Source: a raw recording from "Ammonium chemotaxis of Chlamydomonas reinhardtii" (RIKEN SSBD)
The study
Petri dish assays of ammonium chemotaxis in a swimming green alga, comparing wild-type strains, motility, phototaxis and ammonium-transport mutants and AGG1 transgenic lines. Cells lie in ammonium-free liquid about 2 mm deep (published protocol: 10^6 cells/ml, even white light) between two 20 mm agarose blocks, one with 21 mM NH4Cl and one with none; a gradient develops by diffusion over 24 h.

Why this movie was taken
It is one of three similar four-dish series of cells grown autotrophically and assayed without acetate. By handwritten tags, the left column is CC-124 (agg1-) and the right column CC-125 (wild-type AGG1). Each dish has a block at left and right; which holds ammonium is not marked, and any difference between rows is unrecorded. Green is the algae's own pigment and reflects local cell density, through movement or division; single cells are not resolved. Frames 1, 2, 3, 5 and 9 are photos at 0.0 (setup), 3.4, 6.0, 12.4 and 24.3 h; the others are black, with no photo. About 240 µm/pixel, estimated. Dishes were cropped, centred, rescaled and tiled, so small shifts remain; exposure, tint and glare vary.

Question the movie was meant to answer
How is each strain distributed in the dish over about 24 h, relative to the two blocks, without acetate?

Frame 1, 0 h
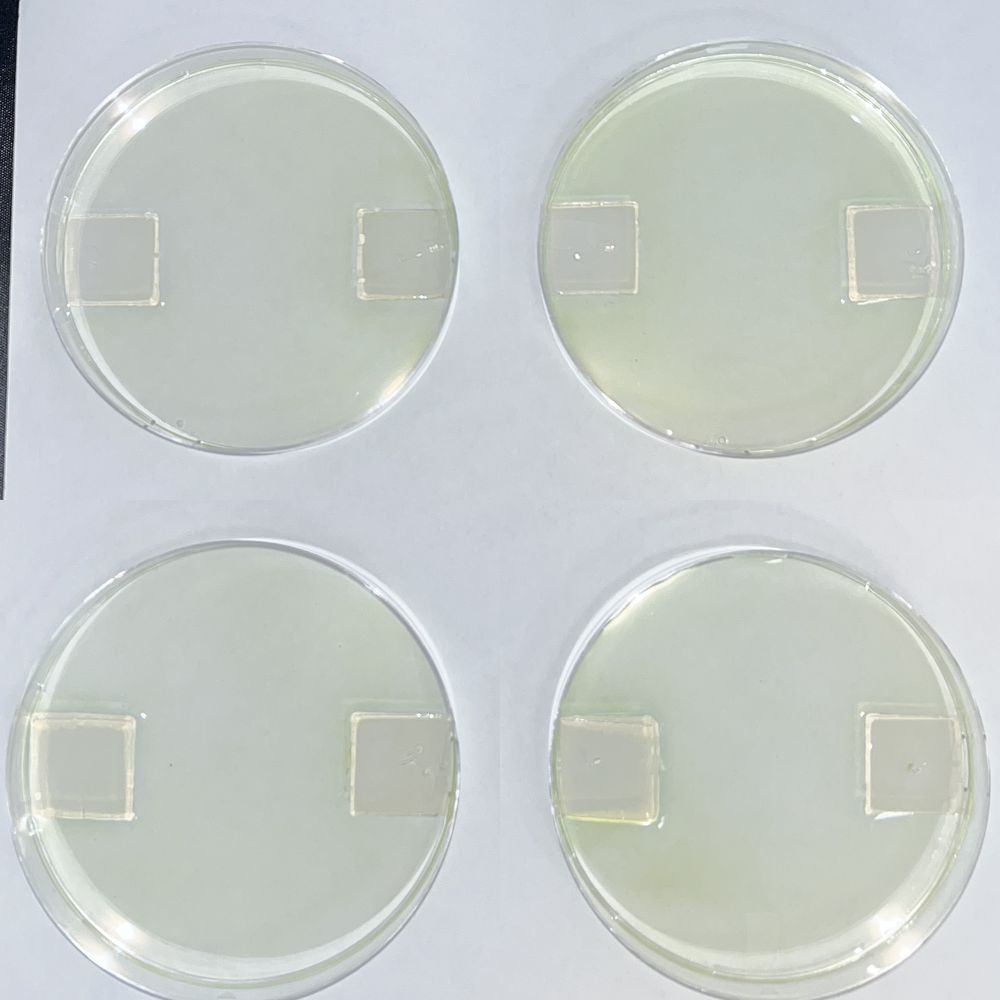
Each dish holds swimming *Chlamydomonas reinhardtii*, single-celled algae that pull themselves along with two flagella and steer towards or away from light and some chemicals. In other work these cells swim up ammonium gradients, ammonium being a preferred nitrogen source, and responsiveness depends on nutritional state. Without acetate, photosynthesis is their main carbon and energy supply. AGG1 is known to influence the direction of phototaxis, so comparing CC-124 (agg1-) with CC-125 (AGG1) asks whether it also affects ammonium attraction.

At setup the cells are spread through most of the liquid as a pale haze of their own pigment, while the agarose blocks remain nearly clear because cells lie around them. Neither strain has formed a strong accumulation at one block. CC-125 does start uneven, with greener patches along part of the rim and, in the lower dish, below the left block; upper CC-124 has a fainter patch beside the right block.

Ammonium should barely have left its block, since diffusion takes hours to cover centimetres, although a swimmer moving about 100 µm/s could cross the gap in minutes. This patchiness therefore probably reflects pouring or early phototaxis, and is the baseline for later changes. Which block holds ammonium cannot yet be inferred.

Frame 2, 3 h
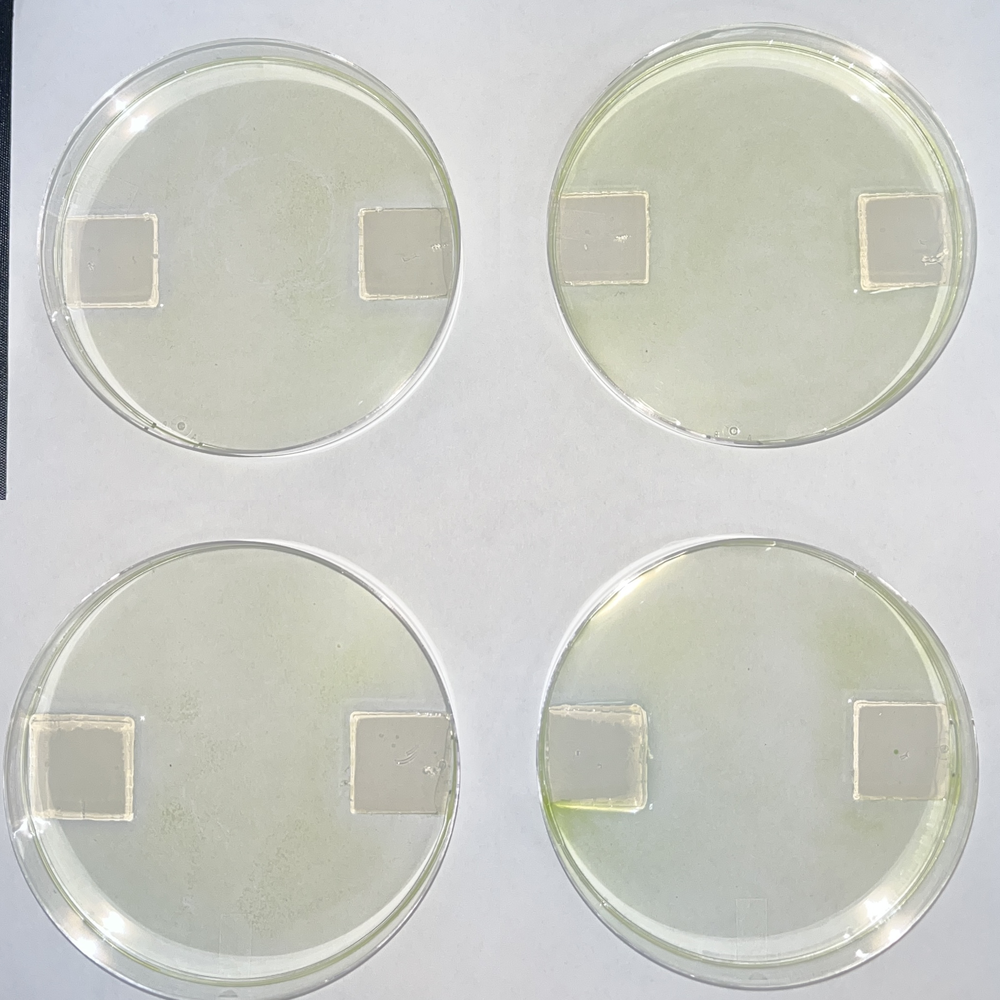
The algae are redistributing, most clearly in lower CC-125, where cells are now sparser at the dish centre than nearer the blocks and the earlier patch below the left block has dispersed. They now form diffuse patches around the right block, strongest on its upper side, but also a fainter patch above the left block and a dense band where the left block's lower edge meets the wall. Three hours is too short for much photoautotrophic division, so this is mainly swimming. By now ammonium should have spread several millimetres from its block, so the right-hand patches could be early chemotaxis. Cells gather near both blocks, however; the left-hand band builds on an edge that was already green at setup, and phototaxis or trapping in that corner could produce it.

CC-124 cells have instead become mottled and grainy across mid-dish, probably by settling, sticking to the bottom or clumping; lower CC-124 shows only a faint patch near its right block. Upper CC-125 stays widely spread, greener along its rim. Because the two CC-125 dishes differ, neither a strain effect nor the ammonium side is established.

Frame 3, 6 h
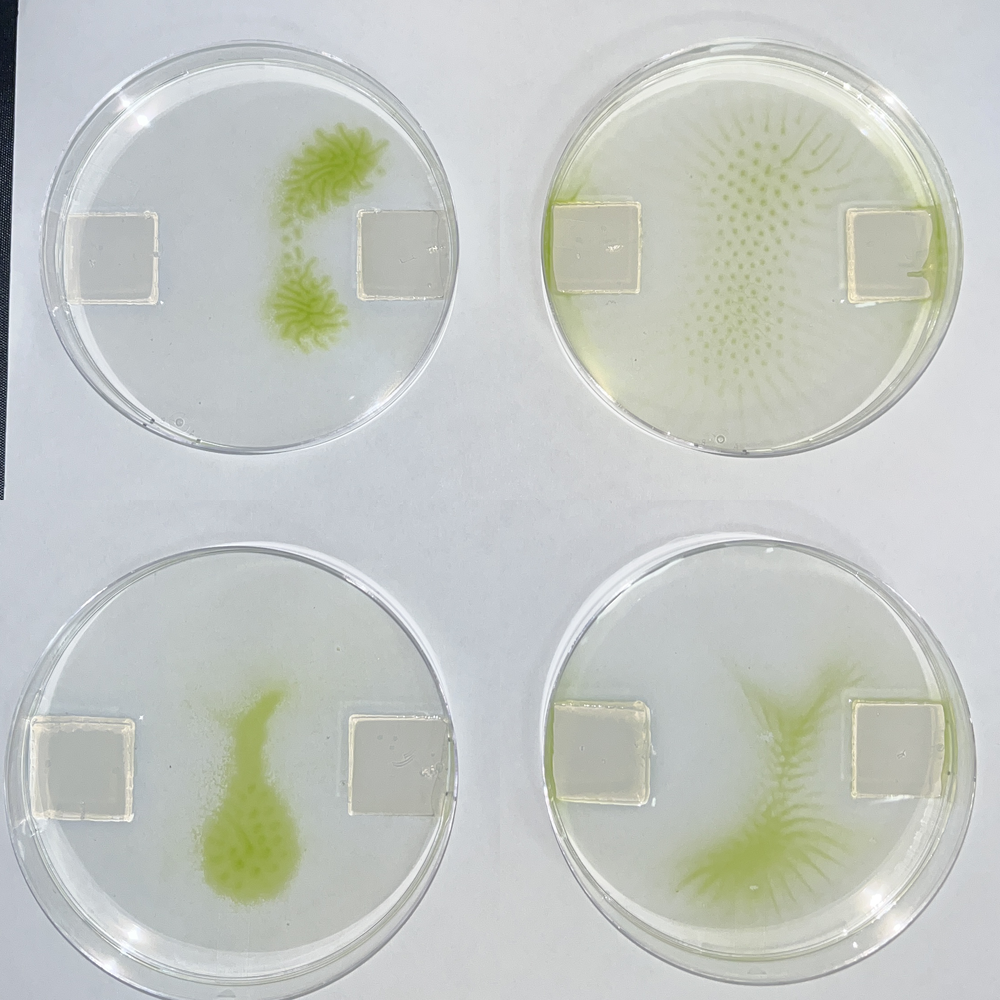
The algae have left much of the liquid and gathered into mid-dish swarms within under three hours, by swimming and flow rather than division alone, since the surrounding liquid thinned or cleared. The swarms' spots and branching fingers are typical of bioconvection: in other work, *Chlamydomonas* swim upward, crowd near the surface and, being denser than water, sink in plumes. Spots about 3 mm apart in upper CC-125 are plausible for 2 mm of liquid.

CC-124 forms two tufts curving around the right block in the upper dish, but a central pear-shaped swarm in the lower. CC-125 is spread across a broad spotted field above and forms a branched swarm nearer the right block below. Roughly a centimetre of clear liquid separates the CC-124 swarms from the front of the right block. CC-125 instead fades into haze towards that block, and the lower dish's upper branch ends within a few millimetres of it. No swarm is centred on a block, so ammonium attraction is not established. CC-125 also lines the wall behind both blocks, which probably reflects phototaxis or trapping.

The earlier mottling in CC-124 was probably, at least partly, incipient swarming, and lower CC-125's right-hand patches have not built up at the block.

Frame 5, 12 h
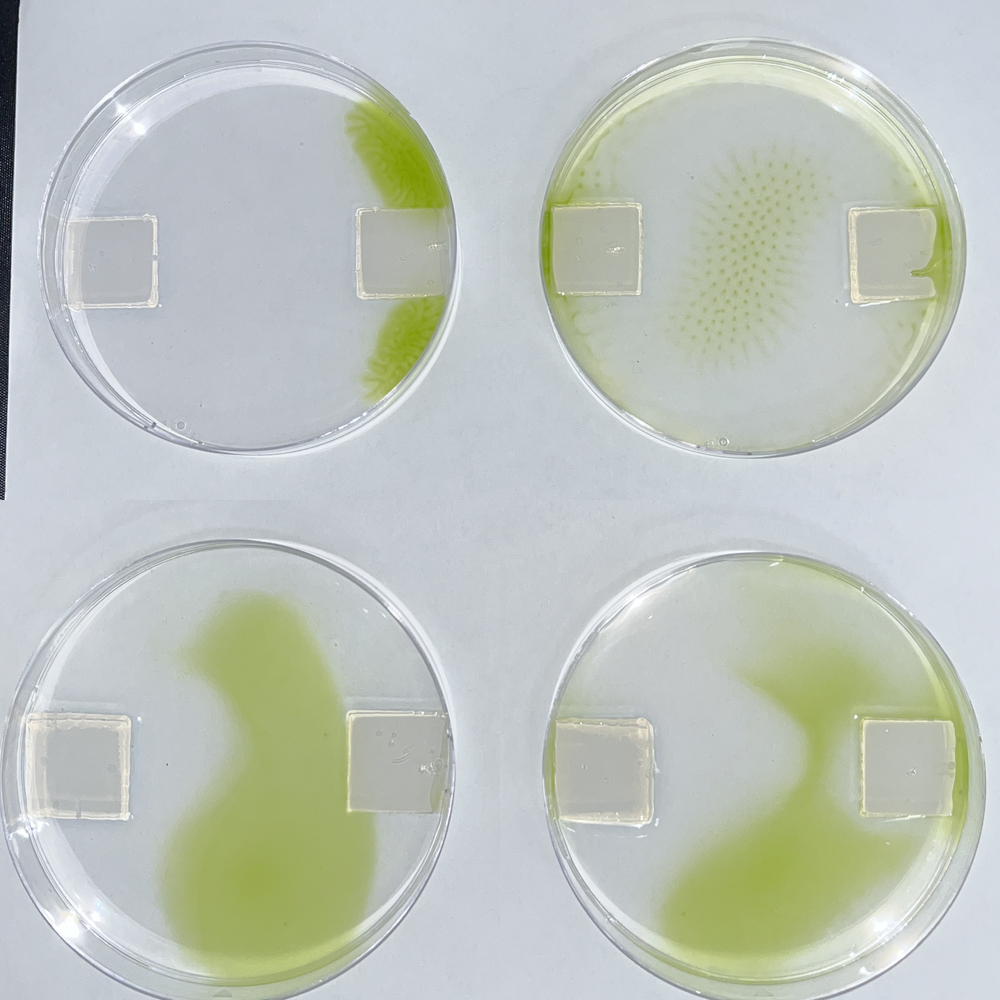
Both lower populations are growing greener as well as moving. Lower CC-124's swarm now covers about four times its earlier area at nearly the same greenness, and total pigment in each lower dish has more than doubled since 6 h, while the upper dishes show no such rise. Spreading alone cannot do that, so cells have probably divided or made more chlorophyll, perhaps fed by ammonium, though this does not explain why the upper dishes lag. Both lower swarms have also lost their bioconvection pattern; cells may have settled or swim upward less, possibly because dividing *Chlamydomonas* lose their flagella.

The algae lean towards the right block in three dishes, most strongly in upper CC-124. Its two tufts have moved roughly 2 cm and packed against the wall on either side of that block, leaving the rest of the dish clear. That is about 1 µm/s, far slower than a swimming cell, so the swarm drifts collectively, perhaps following the widening ammonium gradient. The empty liquid in front of the block suggests that light or the wall also matters. Lower CC-124 touches the right block, while lower CC-125 skirts its front edge.

Upper CC-125 keeps a smaller, convecting central field and lines the wall behind both blocks. The lean is compatible with ammonium on the right but weak evidence for it: by this time in parallel series, upper CC-124 packed around the left block in one, and both CC-124 populations packed along walls in the other.

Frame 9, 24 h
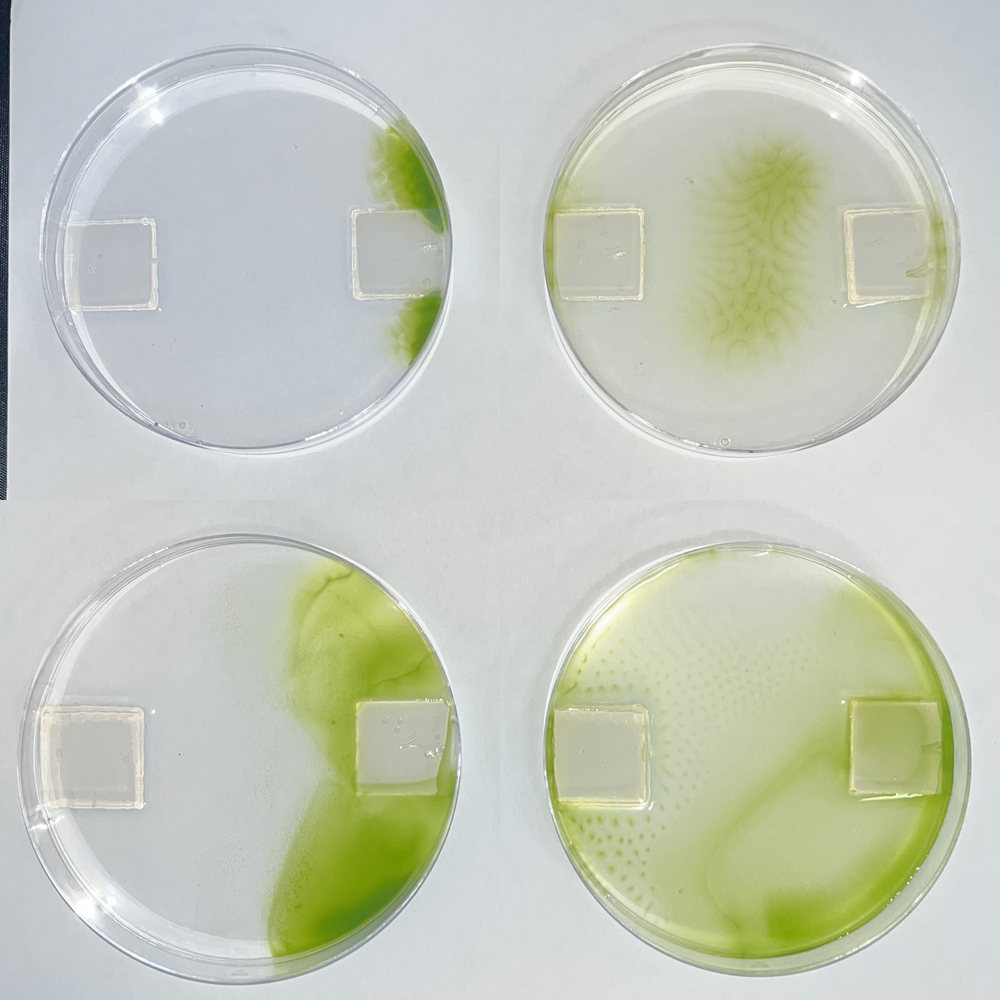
Both CC-124 swarms now sit on the right block's side. The lower one has shifted about 2 cm in 12 h and packed beside the block and along the wall, clearing the left half. Grainy traces behind it are probably settled or clumped cells. The upper tufts have tightened against the wall. Ammonium on the right could draw them, but cells are densest beside that block rather than in front. In parallel series CC-124 ended packed around the left block in one dish and against a wall well away from both blocks in another. Since agg1- cells tend to swim away from light (PMC8309459), phototaxis remains a strong alternative.

CC-125 remains split. The upper dish keeps its central swarm, now greener, with its convection spots turned into wavy ridges. Lower CC-125 has dispersed into haze across almost the whole dish: a strand reaches the right block, whose face is now tinted green, dense bands line the wall behind and below it, and fresh spots surround the left block. Those spots require swimming cells, so permanent settling cannot explain this dish's lost pattern at 12 h. Its total pigment has risen again, by roughly half, so growth or chlorophyll synthesis probably continues. Lower CC-124 has become too dense for its gain to be judged. CC-124 thus ends more one-sided, but two dishes per strain, differing by row, cannot establish an AGG1 effect.

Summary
Chlamydomonas* swims with two flagella, steering by light and, in other work, up ammonium gradients. Here, the cells' own pigment shows where they gather while ammonium diffuses from one block. At 0 h both strains were spread through the liquid, with CC-125 somewhat uneven. By 3.4 h CC-124 was mottled and lower CC-125 had thinned centrally. By 6.0 h most cells had concentrated into mid-dish swarms, too quickly for division alone; their spots, about 3 mm apart in upper CC-125, and fingers indicate bioconvection, in which crowded, upward-swimming cells sink in plumes. By 12.4 h pigment had more than doubled in both lower dishes but not in the upper ones, so growth or chlorophyll synthesis probably joined movement there. Upper CC-124 had packed against the wall on both sides of the right block, lower CC-124 had reached that block, and lower CC-125 skirted it. Upper CC-125 stayed central. By 24.3 h both CC-124 populations lay on the right, while CC-125 remained divided among the centre, walls and both block regions. Slow collective drift probably combined phototaxis and convection, with a possible but unproven contribution from ammonium attraction.

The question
The movie partly answers it. It shows distribution clearly: both strains begin dispersed (0 h) and swarm mid-dish (6.0 h). CC-124 then moves to the right block's side, in the upper dish by 12.4 h and in both by 24.3 h. CC-125 ends less one-sided: centrally and along walls in the upper dish, and on both sides, densest toward the right, in the lower. It does not establish chemotaxis or an AGG1 effect, because the ammonium block is unmarked, light may steer cells, growth changes local density in the lower dishes, and each strain has only two dishes whose rows differ without explanation. The right-hand bias does not identify the ammonium source: in parallel series CC-124 packed around the left block in one dish and against a wall away from both blocks in another.

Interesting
First, upper CC-124 arcs around the right block at 6.0 h and later packs beside it, leaving its front clear. Cells might prefer an intermediate ammonium level, or light and the wall might override attraction. Confidence is high in the pattern, low in the cause. Two-blank dishes, swapped blocks, diffuse light and ammonium measurements would separate these.

Second, both CC-125 dishes line the wall behind both blocks at 6.0 h, whereas CC-124 does not. Opposite phototactic signs could explain this; confidence is moderate to low. Phototaxis mutants still perform ammonium chemotaxis in another assay (PMC11621555), so repeating this under infrared imaging in darkness, with such mutants and AGG1 transgenics, would test it.

Third, both lower swarms gain pigment between 6.0 and 12.4 h just as their convection pattern vanishes, and spots reappear in lower CC-125 by 24.3 h. Cells may divide, losing their flagella, before daughters swim again; ammonium may feed this growth. One parallel series also greens most in its lower row, but another greens in CC-125 only. Confidence is high in the pigment rise, low in its cause. Cell counts, chlorophyll per cell, ammonium measurements and side-view tracking would help.

